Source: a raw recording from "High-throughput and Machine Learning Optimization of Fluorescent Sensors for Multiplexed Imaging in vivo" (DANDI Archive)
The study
A project to optimize genetically encoded calcium indicators. Neurons in the primary visual cortex of living mice express one green or red sensor and are filmed by two-photon microscopy at several fields and depths.

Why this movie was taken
It is one of many recordings made to see how well each sensor reports neuronal activity in vivo, and was not chosen for what it shows. Mouse C3 (about 90 days old) expresses jRCaMP1b, a red indicator that brightens as calcium rises with firing; imaging site 2, field 3, excitation 1100 nm. The file identifier says "Control" and "21days", not explained further. Drifting gratings were shown, but their times and directions are not in the file. Left: fluorescence, gray, fixed contrast. Right: dF/F in the same field, black -3.3% to white +10.4%, against each pixel's 25th percentile in this clip, smoothed in space and over 3 frames; its fine flickering grain is noise. The clip covers 59.6 s of a longer recording (raw frames 4214-6013 of 9640, 30 per second), with 12 averaged per frame, about 0.4 s apart, so fast events are blurred. Motion and bleaching are not corrected. Depth is not clearly stated, scale is not recorded, and the picture may be rotated or mirrored.

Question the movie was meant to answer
Does jRCaMP1b fluorescence change in this field during the visual stimulation period, and if so where, when and by how much?

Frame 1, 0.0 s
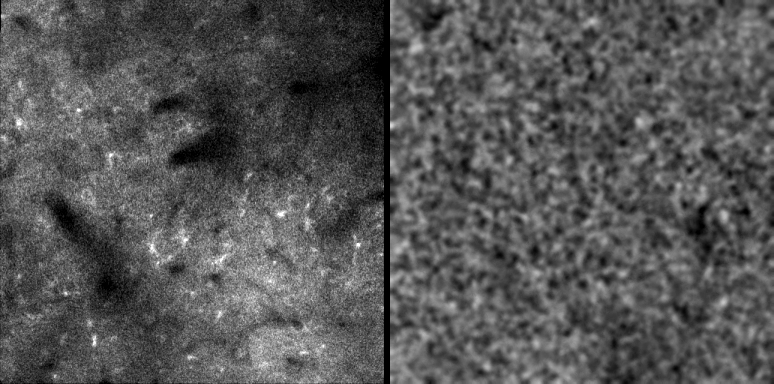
This is layer-unspecified primary visual cortex of a living mouse, where neurons expressing jRCaMP1b fill the tissue with a diffuse glow. Most of it probably comes from neuropil, the dense mesh of dendrites and axons, since few cell bodies stand out. Blood vessels carry no sensor and also absorb light, so they probably account for the dark elongated gaps and the smaller dark spots. The small bright puncta and short bright segments could be pieces of neurites or sensor accumulated inside cells; one frame cannot separate these.

When a visual neuron fires, voltage-gated channels admit calcium, which binds the sensor's calmodulin domain and makes the red protein brighter. Gratings drifting in a neuron's preferred direction should therefore raise its signal, and many inputs active together should lift the neuropil. In other work jRCaMP1b rises and decays slowly, over hundreds of milliseconds or longer, so sustained responses should survive the averaging here.

At this moment the network shows no clear response: dF/F is mostly noise grain around baseline, with no cell-shaped or field-wide rise. One small patch lies below its baseline, near bright puncta beside a dim, possibly vascular area; lower calcium, blood flow or slight tissue movement could explain it. Whether a grating is on is unknown.

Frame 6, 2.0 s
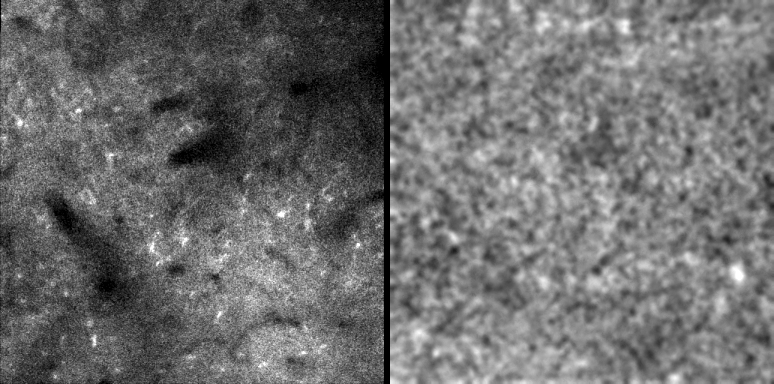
The neuropil brightens together across most of the field, the first change here that looks like a population calcium response. Mean fluorescence climbs by about 4 percentage points between 0.0 and 0.4 s, reaches nearly 5 by 0.8 s, then largely holds with slight easing by 2.0 s; the three-frame smoothing of dF/F makes the rise look slower and smaller. The added signal is large where sensor is bright and small over the presumed vessels, as expected if it comes from sensor in neurites. The tissue hardly shifts, so movement is an unlikely cause. Probably many axons and dendrites admitted calcium at once, driven by a grating or by a spontaneous change in brain state.

One compact spot near the lateral edge of the field, beside the bright puncta, rises further, to about 16% above its own baseline at 1.6 s, and is still bright at 2.0 s. A second, against the oblique vessel, rises with it to about 14%. Persistence over several frames exceeds the noise and suits slow jRCaMP1b signals in active cell bodies or neurite clusters. The earlier low patch fades as the field rises.

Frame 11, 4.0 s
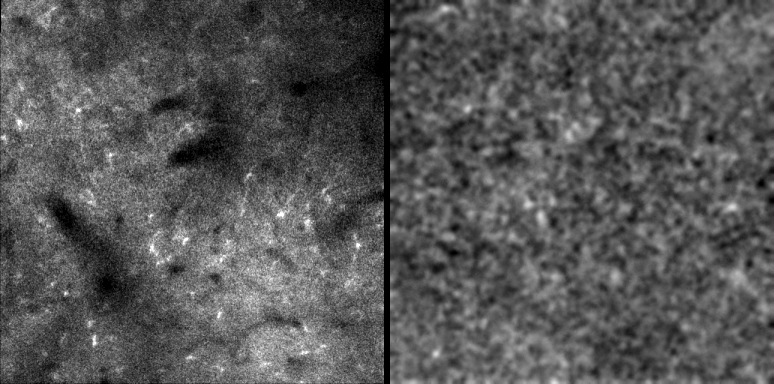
The population signal is subsiding: the neuropil loses roughly 2 percentage points of fluorescence between 2.0 and 4.0 s, mostly gradually, and at 4.0 s still keeps nearly half of its rise. Probably the shared drive weakened or adapted and neurites pumped calcium out, while jRCaMP1b, known to release calcium slowly, stretched the decline. The areas over presumed vessels now contrast less with their surroundings, as expected if the signal left the neuropil. The fine structure stays in place and equally sharp, so a reversing focus shift is unlikely.

The compact spot near the lateral edge stays above 10% until 2.8 s, then fades to about 7% by 4.0 s, a sustained response rather than a brief flash. The site against the oblique vessel holds through 3.6 s and drops by 4.0 s. Meanwhile another spot beside the large central vessel brightens, reaching about 25% at 2.8 s, and then gives way to a weaker adjoining patch that persists at 4.0 s. Its rise against the falling neuropil suggests local activity, perhaps in a neurite or cell, with firing timed differently from its neighbours.

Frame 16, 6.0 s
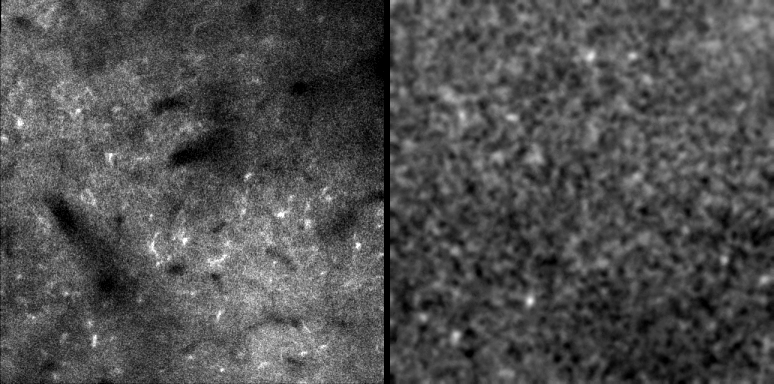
Activity is now local as well as population-wide: several compact sites brighten for a second or so while the neuropil dips at 4.4-4.8 s and rises again by 5.6 s, about 2 percentage points of fluorescence each way. A spot near the central puncta is strongest at 4.0-4.4 s. Two flanking the lower end of the long oblique vessel jump to about 20% above baseline by 4.8-5.2 s and weaken by 6.0 s. Two more near puncta above that vessel are strongest around 5.2-5.6 s, then fade; another, farther away, peaks at 5.6 s and remains at 6.0 s.

Their small size suggests axonal boutons, pieces of dendrite or small parts of cells, where calcium probably entered during firing and jRCaMP1b prolonged the signal. Their overlapping timing, together with the neuropil's return, could reflect shared input. The tissue barely shifts through this interval, so neurites sliding into focus are an unlikely explanation. By 6.0 s the neuropil is lower on the spotted vessel's side and beyond than across the opposite half, so this second rise was uneven, unlike the first.

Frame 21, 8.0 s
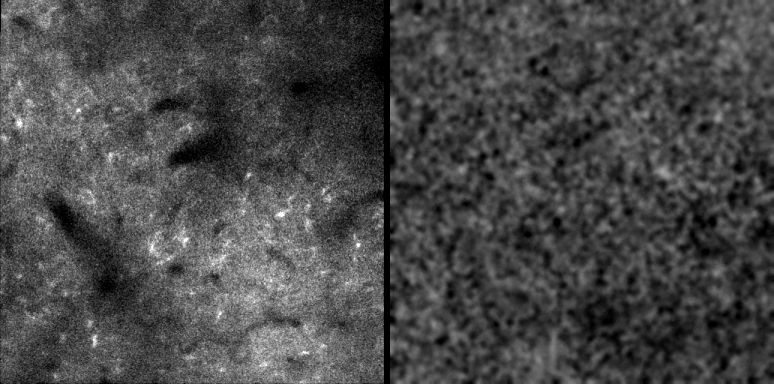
The network goes through a lull and is only starting to reactivate at the end. Field-wide fluorescence falls by roughly 3 percentage points between 6.0 and 6.8-7.2 s, stays low at 7.6 s, and has begun to climb by 8.0 s, by somewhat under a point; the smoothed dF/F at 8.0 s already borrows from the next moment. The compact sites active earlier fade by 6.4-6.8 s, so neurites were probably clearing calcium as shared input weakened.

The drop from the 5.6 s bump takes about a second, a pace that suits calcium removal reported through a sensor whose signal halves in about 0.5 s after a stimulus [PMC4846379]. The renewed rise across many neurites together would fit a grating or spontaneous drive; it is too small yet to tell.

A patch beside the curved lower vessel drops most, from 6.8 to 7.6 s, then largely recovers; vessel dilation may add to lower calcium there. Near the lower edge, a faint glow at 7.6 s becomes a narrow streak at 8.0 s, possibly a neurite.

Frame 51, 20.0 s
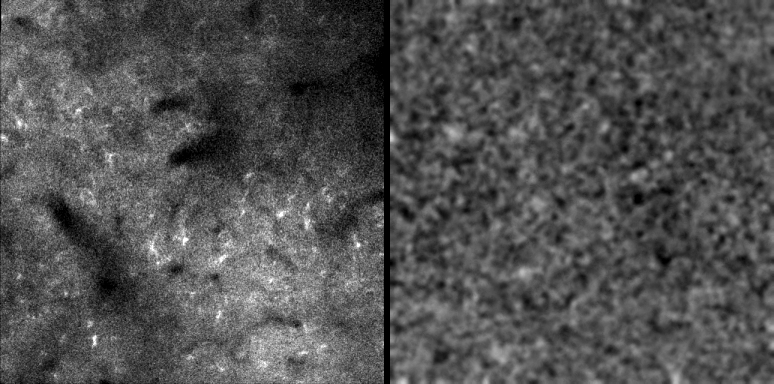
The neuropil alternates between high and low states at regular spacing: rises begin at about 0, 8 and 16 s. Gratings are now the likeliest drive. Published tests of this sensor used 4 s blanks followed by 4 s gratings [PMC4846379], and in other fields of this mouse and in a second mouse the population also tends to rise about 4.5-5.5 s into each 8 s block counted from the start of the recording, as it does here.

Neuropil jRCaMP1b climbs by about 5 percentage points from 7.6 to 9.2 s, stays high to 12.0 s, drops mostly by 12.4-12.8 s, lies low to 15.6 s, then gains roughly 4 points by 16.8 s. It stays raised to 18.0 s and declines to about 1% by 20.0 s. The fall after 12.0 s halves in roughly 0.4-0.5 s, close to the 0.5 s reported for jRCaMP1b after a stimulus, so calcium clearance can explain it. It is also largest where sensor is bright, unlike stray light.

A site beside the central vessel is active through 8.4-12.4 s. One beside the bright segment below the oblique vessel brightens at 10.4-12.0 s and again at 18.0-19.6 s, perhaps the same neurite or cell recruited twice. Another, near the curved lower vessel, peaks at 17.2 s.

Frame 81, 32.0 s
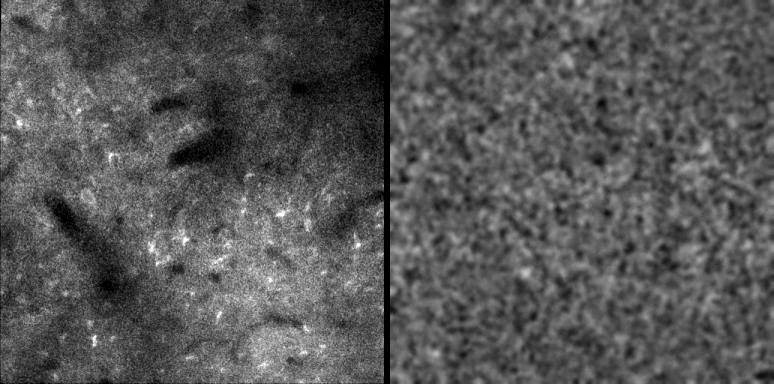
The neuropil goes through another on-off cycle. It sinks after 20.0 s to a low at 21.2-23.6 s, climbs by roughly 4-5 percentage points between 24.0 and 24.8 s, eases through 27.2 s and falls to its next low by 28.8-29.6 s. That low is interrupted: a smaller rise of 2-3 points peaks at 30.0-30.4 s and subsides, before the next rise begins at 32.0 s. High phases of about 4 s strengthen the case for repeated gratings driving many neurites together, while the bump at 30 s falls off that schedule and is probably spontaneous. The added signal is much smaller over the darkest vessels than in the sensor-bearing tissue, so stray stimulus light can be at most a small part.

Two compact sites add neuronal evidence, because uniform light cannot make them. One near the upper edge is visible at 24.8 s, reaches about 25% above baseline and stays bright to 28.4 s as the neuropil falls. Another, next to a small dark spot beside the oblique vessel, is strong at 25.6-27.6 s, about 20% at its peaks, and weak by 28.0 s. Both are near baseline by 29.2 s. These are probably cell bodies or neurites that prefer this stimulus, their firing sustained for seconds and then calcium cleared. Neither clearly brightens at 32.0 s.

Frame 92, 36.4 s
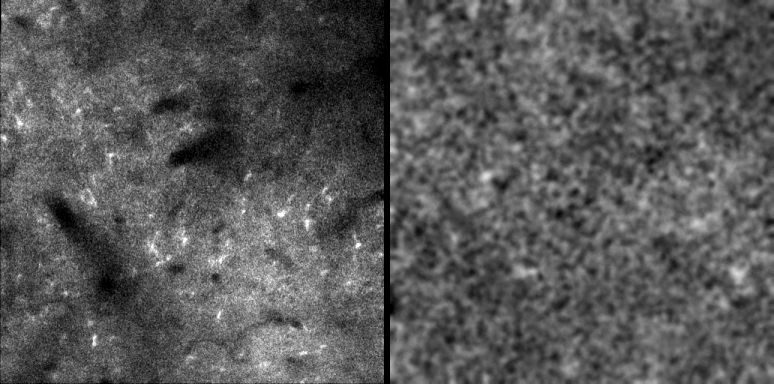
The network enters another high phase on the roughly 8-second rhythm. The neuropil gains about 4 percentage points of fluorescence between 32.0 and 32.8 s, holds through 34.0 s, eases through 35.6 s and by 36.4 s has lost most of its rise, though it is still 2 points above its low. The gain in each part of the field follows how bright its sensor is, which favours calcium entering many neurites over stray light added evenly.

Recruitment differs between sites. One beside the small upper vessel and others near the upper edge peak around 33.2-34.0 s, then mostly weaken. One against the oblique vessel stays at 11-18% through 35.6 s and drops to about 7% at 36.0 s, while another beside the puncta cluster persists more weakly. The site near the lateral puncta is raised from 32.8 s and strongest at 35.6-36.0 s.

The lateral site and the one against the oblique vessel were also both active in the first high phase, at 0.4-3.6 s, four cycles earlier. If eight directions run in 45-degree steps, four cycles separate opposite directions of the same orientation, so these cells or neurites are probably tuned to orientation. Brief and sustained responses then reflect different firing within one stimulus. The tissue barely shifts, so dark patches along the opposite edge do not point to movement.

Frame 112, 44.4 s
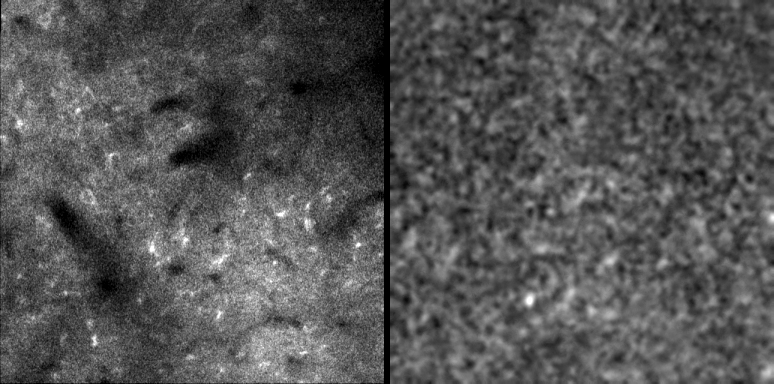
The network completes another cycle of the roughly 8-second rhythm, with neuropil jRCaMP1b lowest at 38.0-39.6 s, up about 3-4 percentage points by 40.4 s, highest around 40.8-41.2 s and mostly down by 44.4 s. A sixth rise on schedule again favours repeated gratings driving many neurites together.

Two compact sites respond much more strongly than the neuropil, at different times. One near the upper edge brightens with the population at 40.4 s, reaches about 26% above its baseline at 41.6 s, and is nearly gone by 44.4 s, probably a cell body or neurite driven by this stimulus. It also rose, more weakly, at 8.4-9.6 s, four cycles earlier, the same 32 s repeat seen at other sites and expected of orientation tuning if directions run in order. It lies beside the upper-edge site active at 24.8-28.4 s but is separate from it.

Another, beside the lower end of the oblique vessel, climbs from 42.8 s to about 33% at 43.6 s and is still near 20% at 44.4 s, while the neuropil declines. This same site fired at 4.8-6.4 s, about 4.8 s after a population rise began; now it starts under 3 s after one. That loose timing favours spontaneous firing over a fixed stimulus response. Such focal rises are unlikely to be stray light, and the tissue barely shifts.

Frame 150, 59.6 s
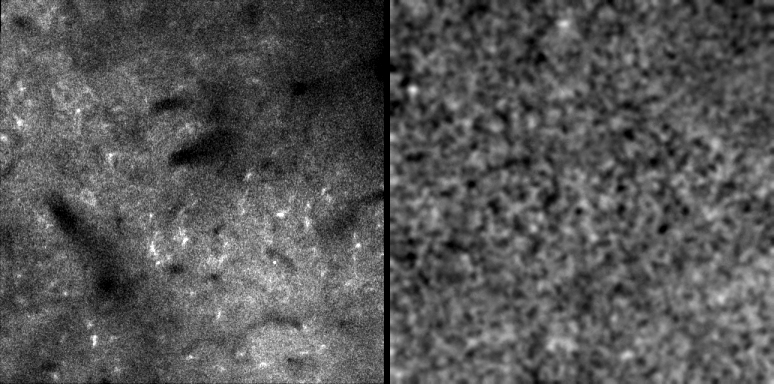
The network finishes on the same roughly 8-second rhythm. Neuropil jRCaMP1b bottoms near 46.0 s, rises at 48.0-48.8 s and holds a plateau to 51.2 s, then falls sharply between 51.6 and 52.8 s. It rebounds by about 3 percentage points at 54.0 s, off schedule and probably spontaneous, then takes its eighth scheduled rise to about 5 points above the 52.8 s low by 57.2 s and declines through 59.6 s. Repeated grating drive remains the likeliest cause. The abrupt drop suits calcium clearance at the sensor's reported half-decay near 0.5 s, without needing movement or stray light.

The site beside the lower end of the oblique vessel fires a third time at 54.0-56.0 s, after bouts at 4.8-6.4 and 42.8-44.4 s. Its delay from the population rise differs each time, so spontaneous firing is likelier than a response to a grating or a blank. At least two other sites flash with it near 54.0-54.4 s, along with the neuropil rebound.

A site near the upper edge, the one active at 24.8-28.4 s four cycles earlier, brightens from 56.8 s to over 20% and is still weakly raised at 59.6 s, supporting orientation tuning. Just above the central puncta, two neighbours fire in turn: one at 56.0-56.8 s, then another at 57.2-58.4 s, which fades by 59.2 s.

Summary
Neurons in this patch of visual cortex carry jRCaMP1b, which brightens when firing lets calcium into the cell. Most of the signal probably comes from neuropil, the mesh of axons and dendrites around dark, presumed blood vessels. The neuropil alternated between high and low states every 8 s, with rises at about 0, 8, 16, 24, 32, 40, 48 and 56 s, each high phase lasting about 2.5-4.5 s. Smaller bumps near 5.6, 30.4 and 54.0 s fall outside that schedule and were probably spontaneous. Repeated grating drive is the likeliest cause of the main rhythm.

Compact sites, probably neurites or cell bodies, added their own transients, often 15-30% above baseline. Two neighbours near the upper edge behaved separately: one was active at 24.8-28.4 and 56.8-59.6 s, the other at 8.4-9.6 and 40.4-43.6 s. Sites beside the lateral puncta and against the oblique vessel were active at 0.4-4 and again at 32-37 s. One site beside the oblique vessel's lower end fired at 4.8-6.4, 42.8-44.4 and 54.0-56.0 s. By 59.6 s the neuropil was declining.

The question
Yes: jRCaMP1b fluorescence changes. The neuropil rises by about 4-5 percentage points across most of the field in each of eight cycles, peaking near 0.8, 9.2, 17.2, 25.2, 33.2, 40.8, 50.8 and 57.2 s. Compact sites change more, up to about 33% at 43.6 s, beyond the top of the displayed scale. Stimulus times are missing, so grating drive is inferred, but from several agreeing signs. The period matches the published protocol of 4 s blank and 4 s grating [PMC4846379], and other recordings in this set tend to rise at the same phase counted from their start. The pattern of responding tissue during high phases repeats best after four cycles, here and in other fields of this mouse. The tissue stays within a small fraction of a cell's width, its fine structure does not blur, and the gain follows sensor brightness, so movement, focus and stray light are minor at most.

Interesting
1. Spatial response patterns repeat every 32 s, the four-cycle spacing, and not at other spacings; in the low phases they do not. If eight directions were shown in 45-degree steps, this is the opposite direction of the same orientation, so parts of the neuropil and several sites are probably tuned to orientation. I am fairly sure of the repeat and less sure of the order; the stimulus log would decide.

2. The site beside the oblique vessel's lower end fired three times, starting about 4.8, 2.8 and 6 s after a population rise. That loose timing suggests spontaneous activity rather than an off-response. I am confident of the timing and moderately confident of the cause; many repeats would test it.

3. Many bright puncta kept their places from 0.0 to 59.6 s and changed by a smaller fraction than the tissue around them, about 3.4% against 4.9% between low and high states. Lysosomal accumulation is an unlikely guess: it was reported for jRGECO1a but not for jRCaMP1a or b [PMC4846379]. They may be other unresponsive fluorescent material or bright neurites. I am fairly sure they persist but not what they are; a lysosomal stain and a second excitation wavelength would test it.

